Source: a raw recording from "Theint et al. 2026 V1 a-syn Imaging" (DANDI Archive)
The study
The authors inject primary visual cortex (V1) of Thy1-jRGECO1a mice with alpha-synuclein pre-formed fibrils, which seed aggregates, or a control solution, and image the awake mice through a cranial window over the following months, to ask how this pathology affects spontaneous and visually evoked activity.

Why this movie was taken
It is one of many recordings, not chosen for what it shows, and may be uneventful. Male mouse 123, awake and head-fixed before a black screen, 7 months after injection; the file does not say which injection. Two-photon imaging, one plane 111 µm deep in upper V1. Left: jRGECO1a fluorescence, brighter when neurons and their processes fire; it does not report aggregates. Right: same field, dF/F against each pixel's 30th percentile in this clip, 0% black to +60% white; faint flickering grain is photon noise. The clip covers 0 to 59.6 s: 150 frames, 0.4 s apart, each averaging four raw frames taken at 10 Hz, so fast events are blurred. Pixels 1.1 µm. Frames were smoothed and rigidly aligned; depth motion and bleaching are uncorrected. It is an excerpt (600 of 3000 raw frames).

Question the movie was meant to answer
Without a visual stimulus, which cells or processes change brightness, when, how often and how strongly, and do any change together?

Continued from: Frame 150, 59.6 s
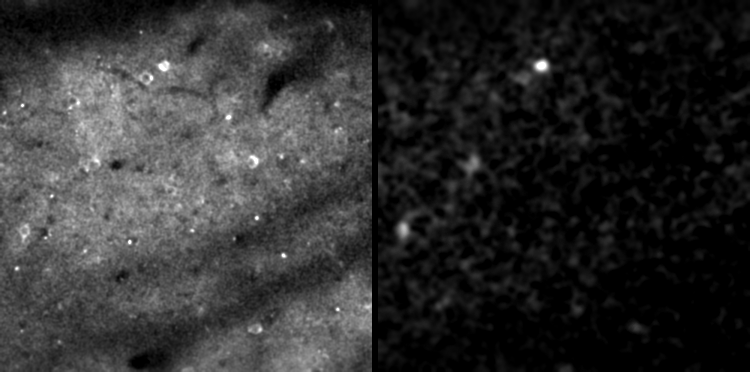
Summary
In awake V1, each spike burst lets calcium into a neuron, jRGECO1a brightens, and clearance dims it again, with a mean half-decay of 110 to 180 ms reported for Thy1-jRGECO1a mice (PMC6181368). One-frame events are therefore expected and need no focus shift to explain them. Without a stimulus, recurrent, thalamic and arousal-related inputs probably keep this tissue firing. Firing is sparse and passes between scattered somata. The upper capillary neuron has long episodes at 0.4 to 3.2 s, 19.6 to 21.6 s and 58.0 s to the end, and shorter strong ones at 8.0, 27.6, 43.6 and 55.2 to 56.0 s. The triangular neuron fires at 7.2 to 8.0, 30.0 to 30.4 and 37.6 s, and the lower ring-shaped soma shows longer elevations, at 9.6 to 12.8 s and 28.0 to 34.4 s. Broader co-activation comes at 3.2 to 4.4, 10.4 to 12.4, 36.0 to 37.2 and 57.6 to 58.8 s. Neuropil rises and falls across the whole field: fluorescence is about 10% above average at 10.4 to 12.4 s and 13% below at 16.0 s, with other deep lulls near 6.4, 14.4, 40.0 and 47.2 s. Steady puncta keep their contrast through these swings, so changes in illumination or depth are unlikely to cause most of them, although small, brief focus shifts cannot be excluded. Neither treatment nor aggregates can be read from this movie.

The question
Largely answered within the minute shown. At least 25 somata, a few processes and the neuropil change brightness. Most events last one to three frames (0.4 to 1.2 s) at 20 to 60% dF/F; the strongest reach the +60% display ceiling, so their true peaks are unknown. The upper capillary neuron has about twelve episodes above 20% and is above that level in 39 of 150 frames; the lower ring-shaped soma manages 35 frames at lower amplitude, and other tracked cells at most 15. Some cells change together. Every mid-left rise above 20% falls within 0.4 s of one in the upper capillary neuron (r = 0.60, not reached when one trace is shifted in time), but the upper neuron also fires alone, as at 8.0, 18.4 and 43.6 s. That value is close to the best that many pairs can give by chance, so it needs the full recording. The lower ring-shaped soma and its fainter companion also co-vary (r = 0.64). The two cells across the large vessel shadow match only because of the single 10.4 to 12.4 s event, and the mid-field pair is not reliably correlated. Many cells follow the neuropil loosely: the number of active somata correlates with its level (r = 0.61).

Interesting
1. The upper capillary neuron fires more often and more strongly than its neighbours, sometimes while the neuropil is almost blank, and ends on a plateau. It could be a highly excitable cell or one receiving stronger input. I am confident of the repeated activity, not of its cause. Tracking it through the full recording and earlier sessions, with aggregate staining and comparison to controls, would test whether this is stable or related to pathology.

2. The central ring cell stays bright without a clear transient; its small rises, about 25% at most, coincide with those of the neuropil. It may be silent, express much indicator, or hold high resting calcium that hides transients. I am moderately sure of the lack of response, unsure why. Visual stimulation, a calcium-independent reference fluorophore and later histology could separate these.

3. A thin process brightens with the triangular soma at 8.0 and 37.6 s, probably a dendrite invaded by back-propagating spikes. It appears attached to the soma in the raw image, and the repetition makes this likely. Faster volumetric imaging of sparsely labelled cells would show whether soma or dendrite leads.

